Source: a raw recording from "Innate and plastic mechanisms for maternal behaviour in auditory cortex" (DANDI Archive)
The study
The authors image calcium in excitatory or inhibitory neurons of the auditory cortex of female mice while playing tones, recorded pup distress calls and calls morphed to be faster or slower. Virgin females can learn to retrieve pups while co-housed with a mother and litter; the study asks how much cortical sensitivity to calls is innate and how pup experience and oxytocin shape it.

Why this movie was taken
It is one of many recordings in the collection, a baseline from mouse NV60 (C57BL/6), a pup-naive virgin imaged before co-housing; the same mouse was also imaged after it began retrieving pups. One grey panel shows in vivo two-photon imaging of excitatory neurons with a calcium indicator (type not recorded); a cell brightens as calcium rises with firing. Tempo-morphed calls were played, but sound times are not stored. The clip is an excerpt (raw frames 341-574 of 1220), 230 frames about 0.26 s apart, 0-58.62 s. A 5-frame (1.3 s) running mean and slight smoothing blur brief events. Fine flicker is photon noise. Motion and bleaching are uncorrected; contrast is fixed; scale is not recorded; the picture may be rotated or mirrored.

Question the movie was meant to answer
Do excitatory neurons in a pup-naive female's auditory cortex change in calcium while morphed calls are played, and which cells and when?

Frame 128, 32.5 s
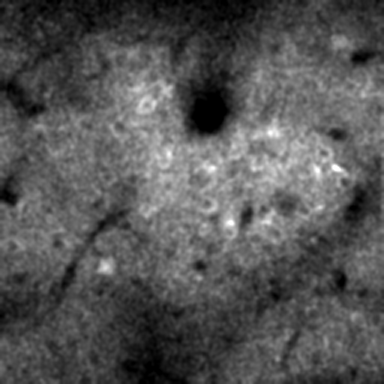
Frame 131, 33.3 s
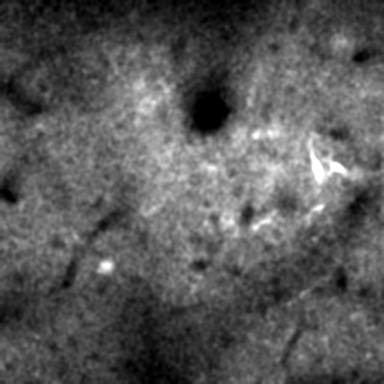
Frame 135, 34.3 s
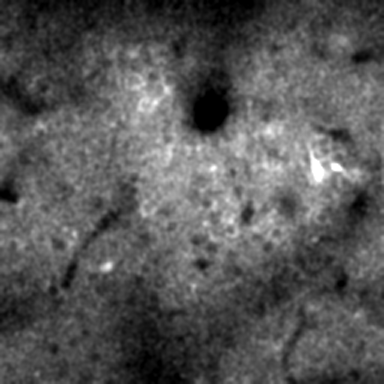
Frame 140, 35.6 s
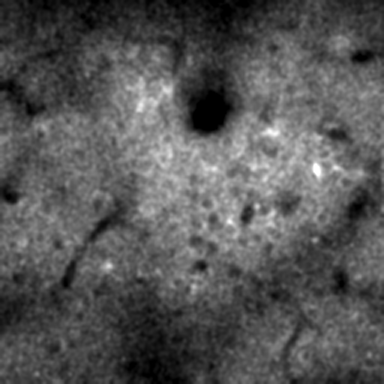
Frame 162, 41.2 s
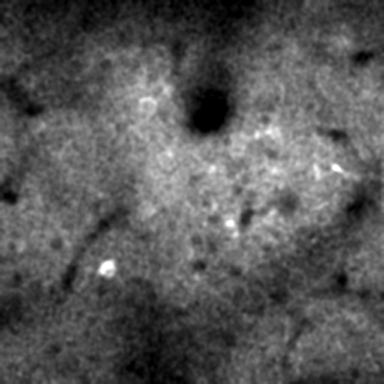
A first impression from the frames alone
A small local group lights twice, about 9 s apart, with a different leading member each time. Seen: near 33 s both tapered bodies become intense. Near 42 s the smaller body, the oblique streaks and the spot across the large vessel return, but the larger body stays a faint sliver. The larger body's first signal outlasts the return of the plane and fades over several seconds. Inference: partly overlapping members of a local ensemble share an input, and the larger cell's spiking failed or was much weaker the second time. A pure depth change should have revealed both bodies in similar proportion. Alternatives are a different tilt or depth at the second event, or a movement-related drive to both cells.

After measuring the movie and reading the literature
One neighbouring neuron drops out of second flash
In a mouse's auditory cortex two neighbouring excitatory cells lit up together during a brief tissue movement, but nine seconds later only one lit up strongly; across two short recordings the second cell strongly joined the first in 2 of 9 events, too few to show that they share an input.

The decisive tests are missing: there is no depth stack, calcium-independent channel, body video or sound timing. One test I could run also went against the shared-input idea. Without the joint event, the correlation between the two cells in this clip falls from 0.49 to 0.02; in a second clip of the same field it falls from 0.58 to 0.27.

What is seen is clear. Two tapered cells lie side by side near the dark vessel band. Near 33 s both become very bright; near 42 s only the smaller does. The larger rises by 220 and then 24 units, the smaller by 334 and 288, while streaks and a far spot return almost equally. The smaller cell rises first even in the first event, so the change is that the larger drops out. A bright cell about 230 pixels away joins both times, so the group is not purely local.

Both events come with a brief loss of image match, probably tissue movement. Could that create the difference? The whole field had nearly recovered early after the first event, but the area around the pair had not (z -6.2), so that comparison is weaker than it looks. With similar local mismatch the larger cell is still z 16.3 after the first event and z 3.1 after the second, and other displaced frames leave it near rest. Depth alone is therefore unlikely but not excluded, because the direction of displacement is unknown. The 5-frame mean blurs order but cannot produce a decay of several seconds; display clipping prevents exact ratios.

Over two clips of one mouse, the larger cell joined strongly in 2 of 9 events of the smaller, doubtfully in 2, and not clearly in 5. Images show each cell bright without the other. I conclude that these are separately firing cells and that the larger fired much less, or not at all, in the second event. A shared drive is possible but rests on two joint events. The smaller cell's link to the distant cell is firmer (6 of 9 events; correlations 0.63 and 0.67 without the joint event). Movement is a plausible driver: 6 of 9 events of the smaller cell coincide with image change, but without the two big events that link is marginal in this clip (p 0.051), and one of five movies shows no such coupling.

The nearest opened paper reports twitch-related activity in a subset of auditory cortical cells that depends on the trigger; variable ensembles and running-related diversity are also published. Only this one-pair example is left as new. The source paper could not be read; its abstract does not mention it.

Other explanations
1. Depth or tilt alone (about 12%). For: both events coincide with image change; the match around the pair stays low through 138-142 (z -4.1), when L is still bright; the two displaced views resemble each other only weakly (0.13 whole field, 0.21 near the pair, disjoint references). Against: streaks and spot return almost equally; L differs about five-fold in z at similar local mismatch; other displaced frames leave L at rest; the view at 138-142 does not resemble the displaced one near the pair (0.04).

2. Real firing in both cells, overlapping by chance (about 25% for the S-L pairing). For: one joint event per clip carries the correlation; here it vanishes without it. Against: both strong L events fall within S events, and the second clip keeps a weak residual.

3. Common sound drive with an unreliable L. For: calls were playing. Untestable: no sound times.

4. Direct S-to-L connection. S leads by two frames, but a 5-frame mean and clipping make that uninformative.

5. Streaks and spot as more ensemble members. They may be S's neurites or out-of-plane structures: st2 follows S (0.64 and 0.71 without the joint event) and fades quickly as the image recovers.

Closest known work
Nearest: PMC13326863 (passages read). Same: brief whisking twitches modulate a subset of auditory-cortex excitatory cells, many of which behave differently when the movement is sound-triggered. Differs: video and many cells; here movement is inferred. Left as new: only this example in a pup-naive virgin, one pair.

- PMC12685297 (passages read). Same: differing auditory-cortex ensembles across repeats of a sound. Differs: timed sounds, holographic stimulation.
- PMC10499203 (passages read). Same: 52% of auditory-cortex L2/3 neurons positively correlated with running speed, diverse within a local group. Differs: running was measured.
- PMC8376248 (passages read). Same: neurons shared between ensembles or in one only. Differs: visual cortex, across days.
- PMC7318612 (passages read). Same: z-motion mimics activity. Differs: boutons, measured correction.

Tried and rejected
- Claim that the plane had recovered by 134-137: true of the whole field, false near the pair (z -6.2); replaced by comparison at similar local mismatch.
- Claim that S and L correlate beyond chance in both clips: it depends on one joint event per clip. The partial correlations of a check (0.39, 0.51) include those events.
- Lateral jump: shifts reach no more than about 1 px.
- Equal displaced views: resemblance too weak; difference correlations sharing a reference in a check discarded.
- Annulus background for L, contaminated by S; replaced.
- Streaks as independent cells: abandoned.
- Post-retrieval session: does not register.
- Activity clusters with image change in 4 of 5 movies, but not in rec_15980958 (r -0.23, p 0.90); structures revealed by displacement may inflate the count in the others.
- Averaging: the 5-frame mean spreads each event by two frames on either side and blurs onset order; it cannot hold L bright for several seconds. Windows at 134 may still contain displaced frames. The excerpt (234 of 1220 raw frames) limits the number of events. Clipping prevents peak ratios. A single plane may miss L firing when displaced.

